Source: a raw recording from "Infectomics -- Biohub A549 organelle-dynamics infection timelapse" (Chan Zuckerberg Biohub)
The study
The archive films live A549 human lung adenocarcinoma cells carrying fluorescent reporters, on a combined label-free and light-sheet microscope, with and without flavivirus infection. With this marker there are 16 Zika fields (well B4) and 4 uninfected control fields (well A4). Fields of one well may overlap, so they are not independent replicates.

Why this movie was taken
It is one of the Zika fields (MOI 5, well B4), recorded as part of the collection and not picked for any event. Left panel: fluorescence, green = G3BP1 (cytosolic; gathers in stress granules), magenta = pAL17, a viral infection reporter. From general knowledge, not the record, such sensors are anchored in the endoplasmic reticulum and move into the nucleus when the viral protease cuts them. Right panel: label-free phase of the same field, one plane. 67 frames, 30 min apart, 3 to 36 h after infection (taking the archive's 'hours post perturbation' as the first frame); 0.227 µm per pixel. Fluorescence is a projection that may not span the whole cell depth, at gamma 0.7 and fixed contrast; the brightest parts can saturate. Bleaching, drift and focus are uncorrected.

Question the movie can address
Do the distributions of G3BP1 and the infection reporter, and the cells' appearance in phase, change over this period, and if so when and in which cells?

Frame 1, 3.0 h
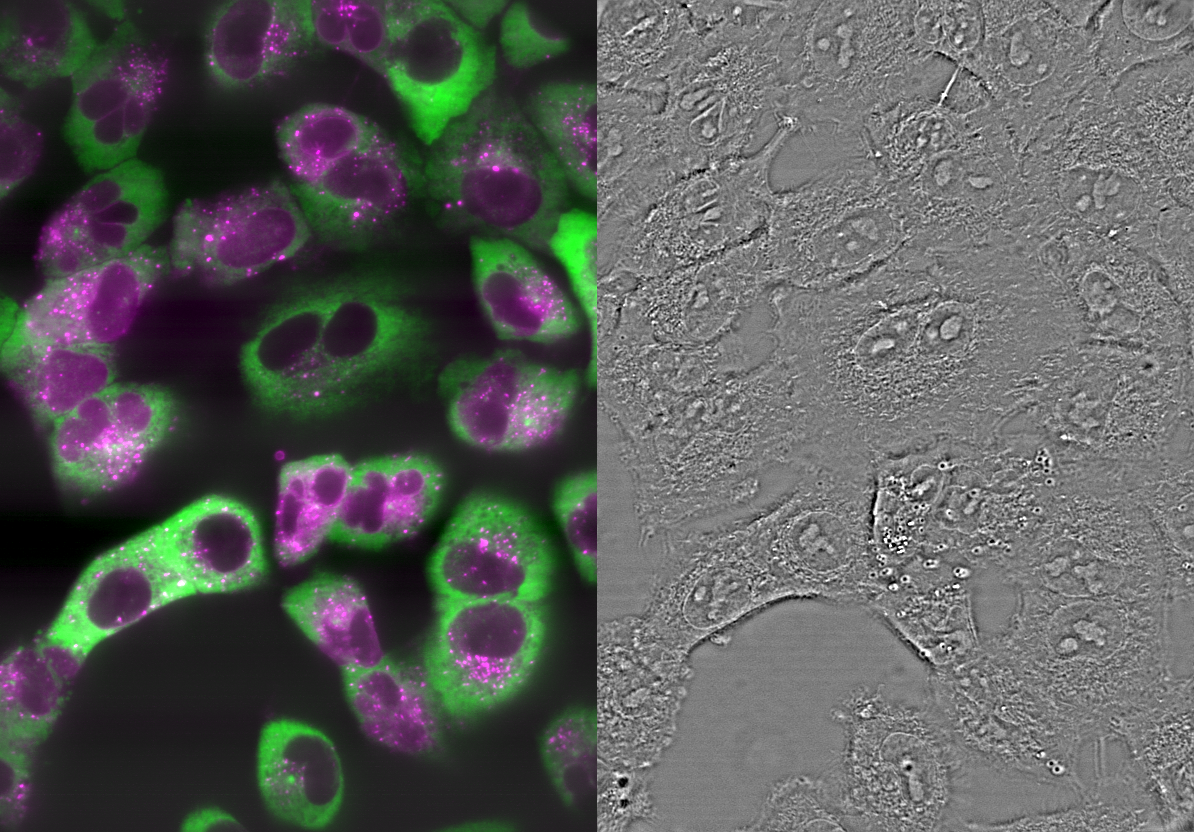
These A549 lung epithelial cells are flat, adherent hosts at the start of a Zika infection. G3BP1 is an RNA-binding protein that normally stays dispersed in the cytosol. When translation initiation stalls, it condenses with untranslated mRNA into stress granules, and in other work Zika often restrains this response. The virus translates its polyprotein and replicates on ER membranes, and its NS2B-NS3 protease should free the ER-anchored reporter to enter the nucleus. The movie therefore asks whether viral protease activity, stress granules and cell damage appear, and in which cells.

At 3 h, most cells look as if infection has not yet reorganised them. G3BP1 fills the cytosol smoothly and is excluded from nuclei, with expression differing widely between cells and no clear stress granules. The reporter sits mostly in perinuclear membranes and puncta, perhaps ER aggregates or lysosomes. Bright specks in the strongly expressing pair bordering the cell-free gap coincide with reporter puncta, so they are weak evidence for granules. Some nuclei carry a faint reporter haze, which may be baseline or out-of-focus signal rather than cleavage. Phase shows spread cells with distinct nucleoli, but one cluster beside the gap already holds refractile vesicles, and several cells have lobed or multiple nuclei, probably pre-existing abnormalities this early.

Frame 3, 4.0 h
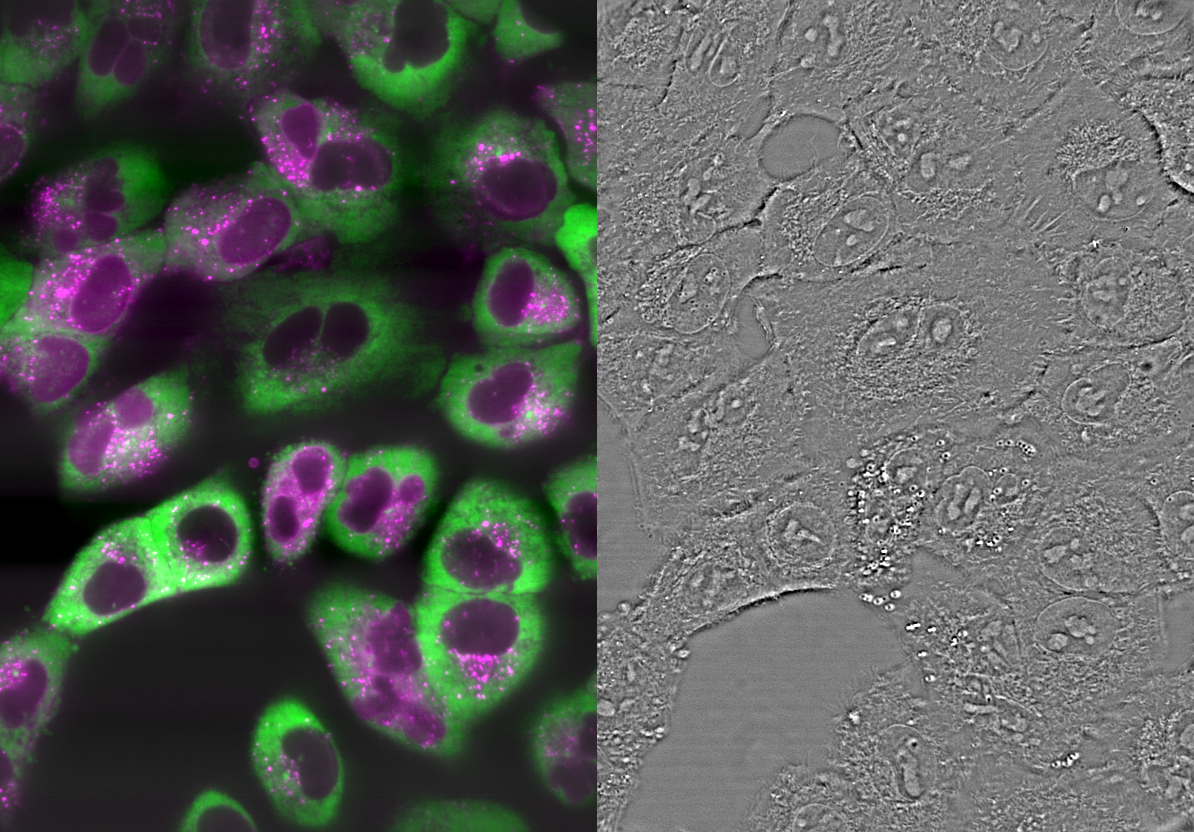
The cells are mainly moving and reshaping within the monolayer, with no clear infection response yet. Beside the gap, the taut edge of one reporter-rich cell lets go between 3.0 and 3.5 h. The cell shifts against its lower neighbour and the bright G3BP1 pair, closing the small opening between them. By 4.0 h the two reporter-rich cells look like one body with several nuclear profiles. Overlap is as likely as fusion, since no membrane marker resolves their border. The adjacent vesicle-laden cell has drawn in to a compact oval but keeps its nuclei and cytosolic G3BP1, so this looks like contraction or early stress rather than lysis.

G3BP1 remains diffuse, and the specks in the bright pair still largely coincide with reporter puncta. Reporter stays perinuclear, its puncta rearranging as organelles would, without a sustained nuclear gain. Detectable protease cleavage is therefore not evident, as expected if viral protein is still scarce this early, though some cells may also be uninfected.

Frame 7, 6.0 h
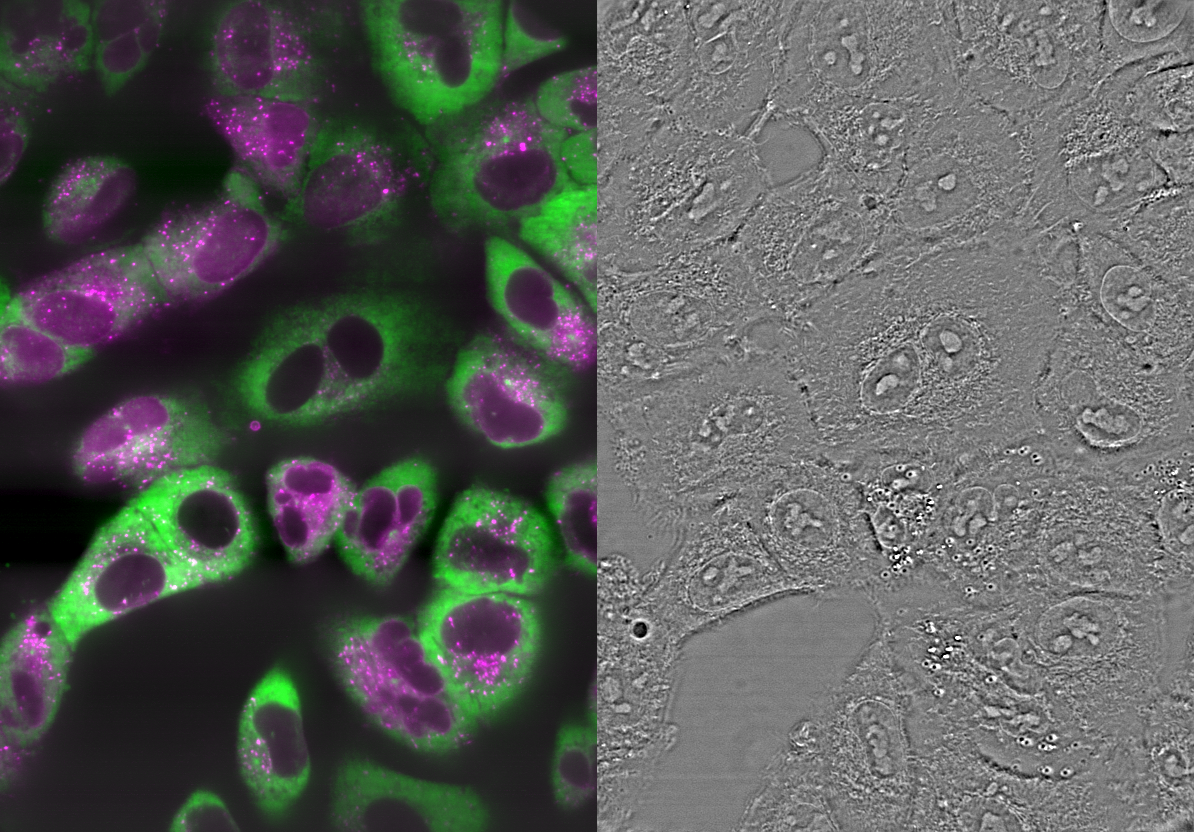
The monolayer is still behaving as a motile, growing epithelium. Cells extend into the large gap from its lower and right sides and nearly close a smaller opening above, while the spindle-shaped cell tapers. Two overlapping reporter-bearing cells above the central binucleate cell slide apart, each keeping one nucleus. At the upper-right edge a cell rounds by 4.5 h, forms two lobes at 5.5 h and has flattened by 6.0 h. This is probably mitosis, though the edge cuts it off and no chromosomes are labelled; if so, infection has not stopped all cell cycling.

The vesicle-laden cell draws in further, packing its refractile vesicles together, but retains cytosolic G3BP1 and distinct nuclei, so it is stressed rather than lysed.

Elsewhere G3BP1 stays diffuse. A G3BP1-bright focus persists beside the nucleus of one right-hand cell, but a single spot among reporter puncta more likely marks a perinuclear aggregate than scattered stress granules. Nuclear haze in the separating cells is slight and may reflect their changing shape, so protease cleavage remains unproven.

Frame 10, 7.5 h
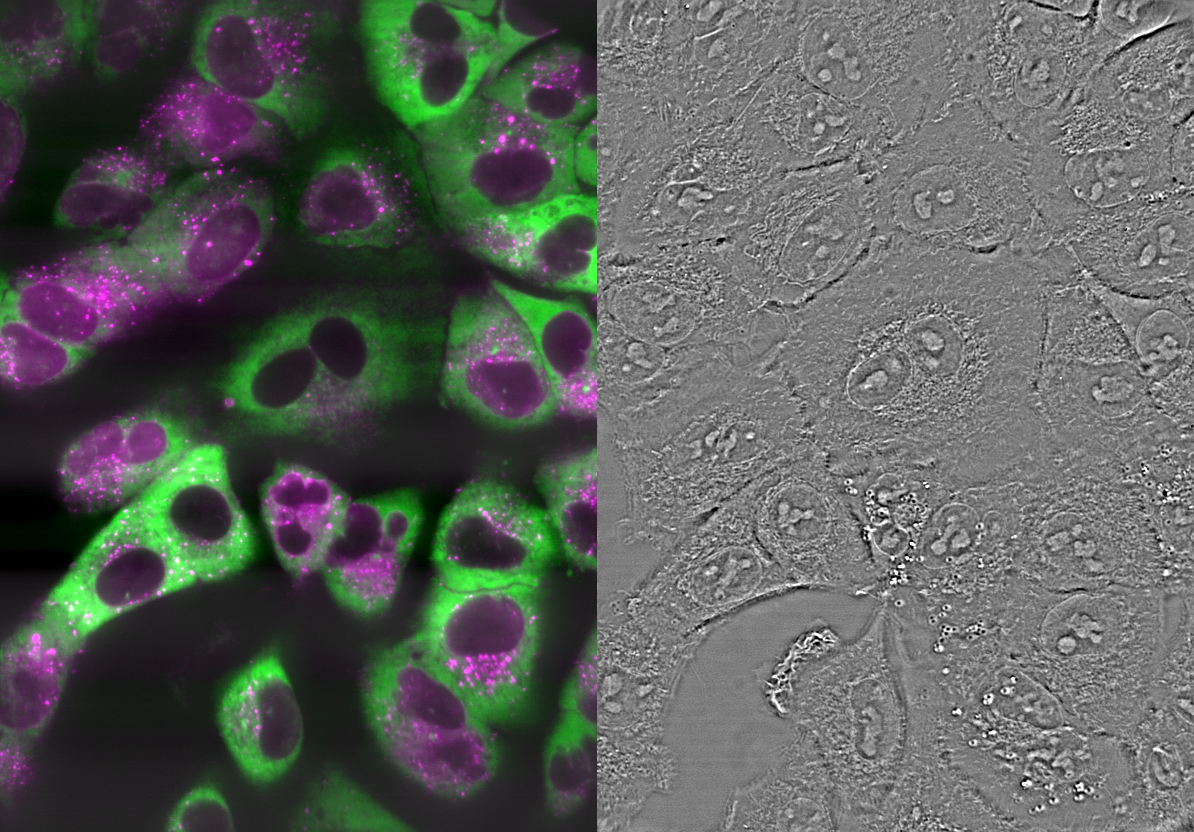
The cells are mostly still moving and reshaping, with no infection response I can separate from that. By 6.5 h they have sealed the small upper opening. The right-hand cell with the G3BP1 focus spreads upward against its neighbour, and its reporter-bearing organelles spread into the extended cytoplasm. Above the central binucleate cell, another cell trails a puncta-bearing process at 7.0 h and has pulled it in by 7.5 h, as a retracting tail would. The spindle-shaped cell shortens to an oval. Rough, folded structures come and go at the large gap's margin, probably membrane ruffles.

The binucleate cell gathers a diffuse reporter patch beside its nuclei while both nuclei stay dark, so this is probably membrane redistribution rather than protease release. Nuclear haze elsewhere shows no sustained rise.

G3BP1 stays diffuse, and the bright pair's specks still mostly overlap reporter. The vesicle-laden cell's vesicles loosen and two nuclear profiles remain, so its tight packing was reversible rather than a steady slide toward death.

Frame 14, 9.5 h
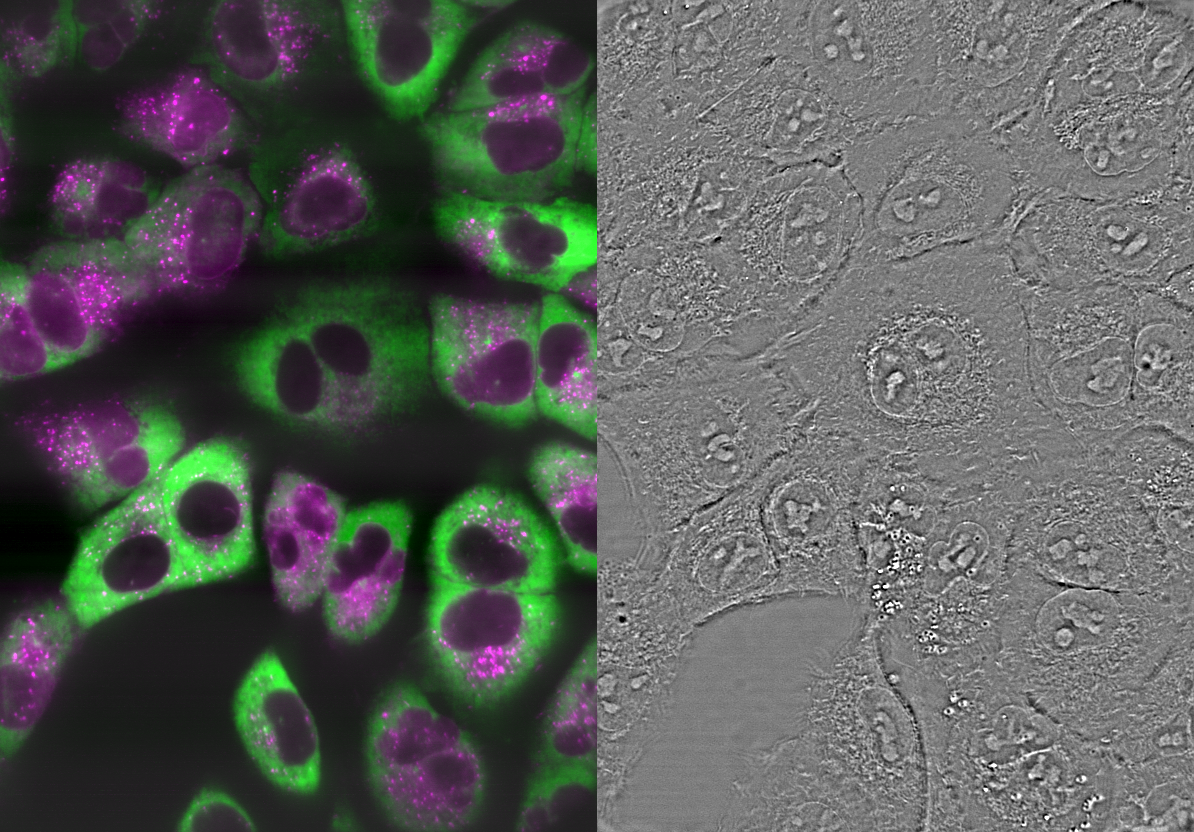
The cells are still packing together and rearranging, with no infection response I can separate from that. The right-hand cell with the G3BP1 focus and its neighbour flatten against each other by 8.5 h, turning a tapered outline into a square one. The ruffle at the large gap is gone by 8.0 h; another shows briefly at 8.5 h beside the small left-edge gap, so these are probably transient protrusions.

The central binucleate cell swings one nucleus upright and draws its granular organelles into a ring around both. Its diffuse reporter patch persists beside still-dark nuclei. Nuclear haze does not rise elsewhere, and in the upper-left cell above the bright pair it fades, which argues against accumulating cleaved reporter there.

The bright pair resolves into two cells with a clear border, and its specks become fewer and fainter, opposite to growing stress granules. The vesicle-laden cell elongates, stringing its vesicles along one side, yet keeps cytosolic G3BP1 and lobed nuclei, so it has not lysed.

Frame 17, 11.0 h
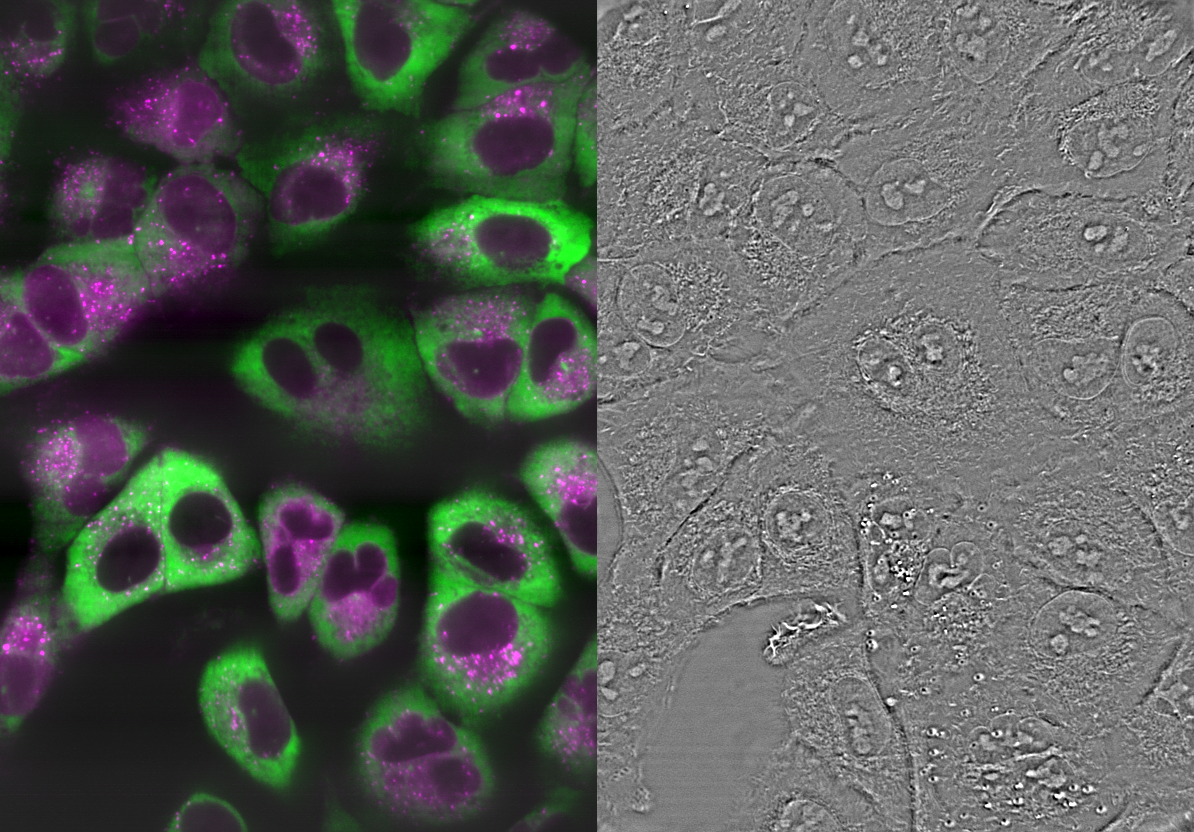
The spindle-shaped cell at the large gap is migrating into the open space, using the ruffling membrane of an active leading edge. A folded ruffle appears beyond its body at 10.0 h, overlain by faint G3BP1 signal that suggests thin cytoplasm. The ruffle shifts along the margin through 11.0 h as the cell broadens and the gap narrows from that side. Such directed, energy-demanding motility argues against severe damage in this cell.

The bright pair press along a straight border. Their specks brighten at 10.0 to 10.5 h while still largely overlapping reporter, so the decline I noted at 9.5 h was fluctuation rather than a trend; stress granules remain unproven. The vesicle-laden cell and the multinucleate one below scatter their refractile vesicles but keep cytosolic G3BP1.

In the upper-left cell above the bright pair, reporter puncta give way to a smoother haze over the nucleus. Overlying ER or focus could explain this as well as cleavage, and other nuclei show no sustained gain.

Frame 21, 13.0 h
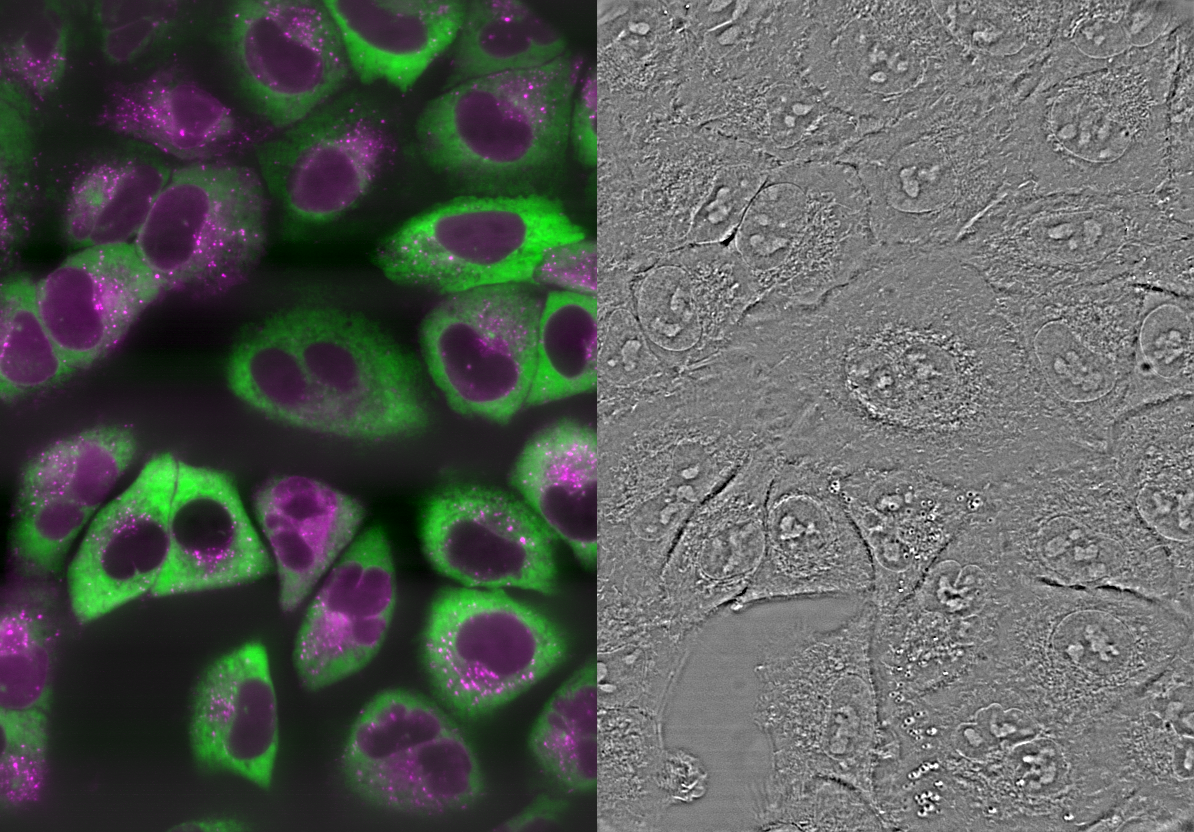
The first plausible sign of viral protease activity appears: reporter signal rises modestly and progressively inside several nuclei, most clearly in the central binucleate cell, the vesicle-laden cell and its multinucleate neighbour. In the binucleate cell, the diffuse perinuclear patch fades as both nuclei gain signal, as expected if NS2B-NS3 is freeing reporter from ER membranes. The right-hand nucleus of the bright G3BP1 pair stays dark, so a uniform background rise is unlikely, although focus, flattening or overlying membrane could still contribute. The gain is small and must persist to be convincing.

G3BP1 remains diffuse, without scattered reporter-free granules, so any early viral protein production is not accompanied by obvious stress-granule assembly. The vesicle-laden cell spreads into a triangle and its neighbour elongates, arguing against imminent lysis. The spindle-shaped cell's ruffle shifts along the margin and is gone by 12.5 h, while the gap narrows further. Cells showing possible cleavage therefore remain intact and able to reshape.

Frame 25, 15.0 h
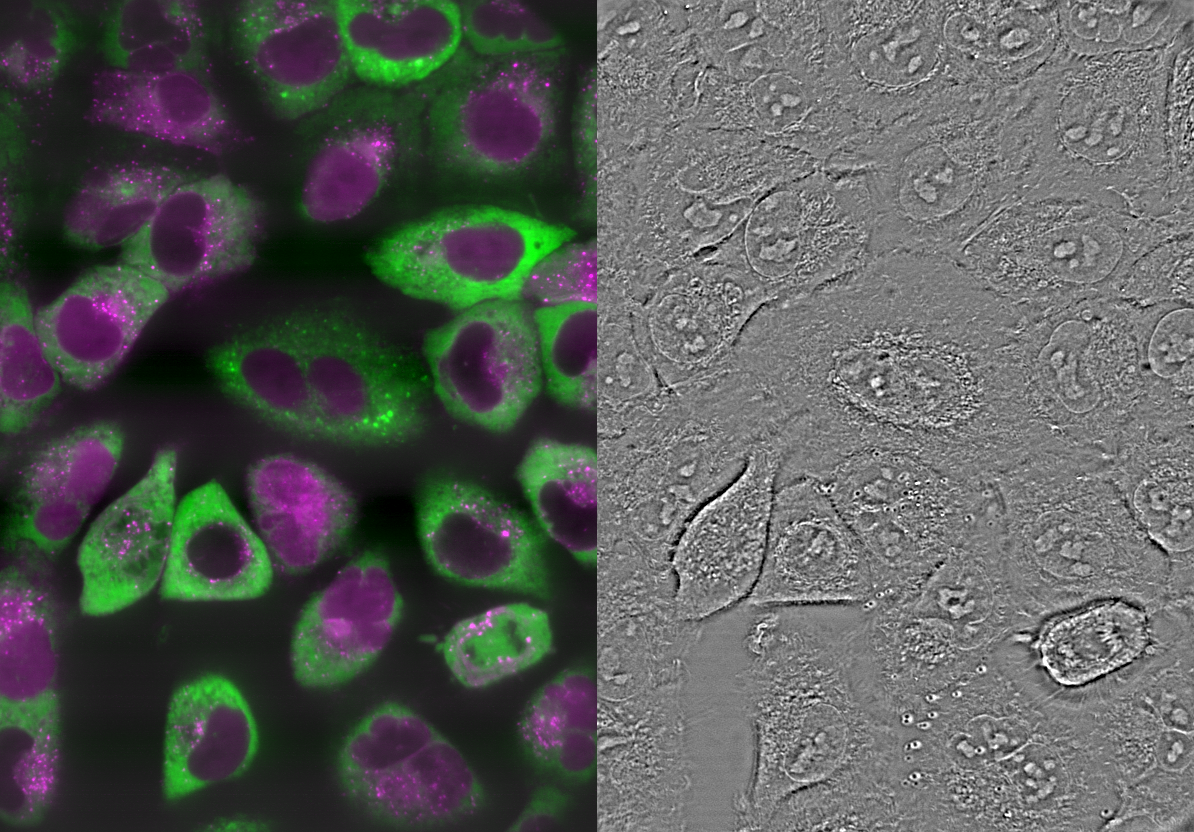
The first convincing stress granules assemble, while two other cells enter mitosis. In the strongly expressing cell at the top edge, G3BP1 foci free of reporter emerge beside the nucleus by 14.0 h, and its left neighbour has small ones by 15.0 h. The central binucleate cell follows between 14.5 and 15.0 h: its diffuse G3BP1 dims and condenses into many cytoplasmic foci, largest to one side of the nuclei and free of reporter. Both its nuclei keep their modest reporter gain, so protease activity may have come first there. A plausible trigger is viral dsRNA activating PKR and stalling translation, but neither is labelled and other stress could do this.

The right-hand cell beside the lower cells gathers reporter puncta next to its nucleus at 14.0 h, then rounds up. By 14.5 h G3BP1 has entered the former nuclear space, indicating envelope breakdown; at 15.0 h the cell elongates, probably in anaphase. The left cell of the bright pair likewise loses its nuclear boundary by 15.0 h and contracts, probably also entering mitosis.

The right-hand cell's nuclear haze faded before rounding, so haze alone remains weak evidence of cleavage. Reporter nevertheless rises in the vesicle-laden cell's nuclei and some upper nuclei, while the bright pair's remaining interphase nucleus stays dark.

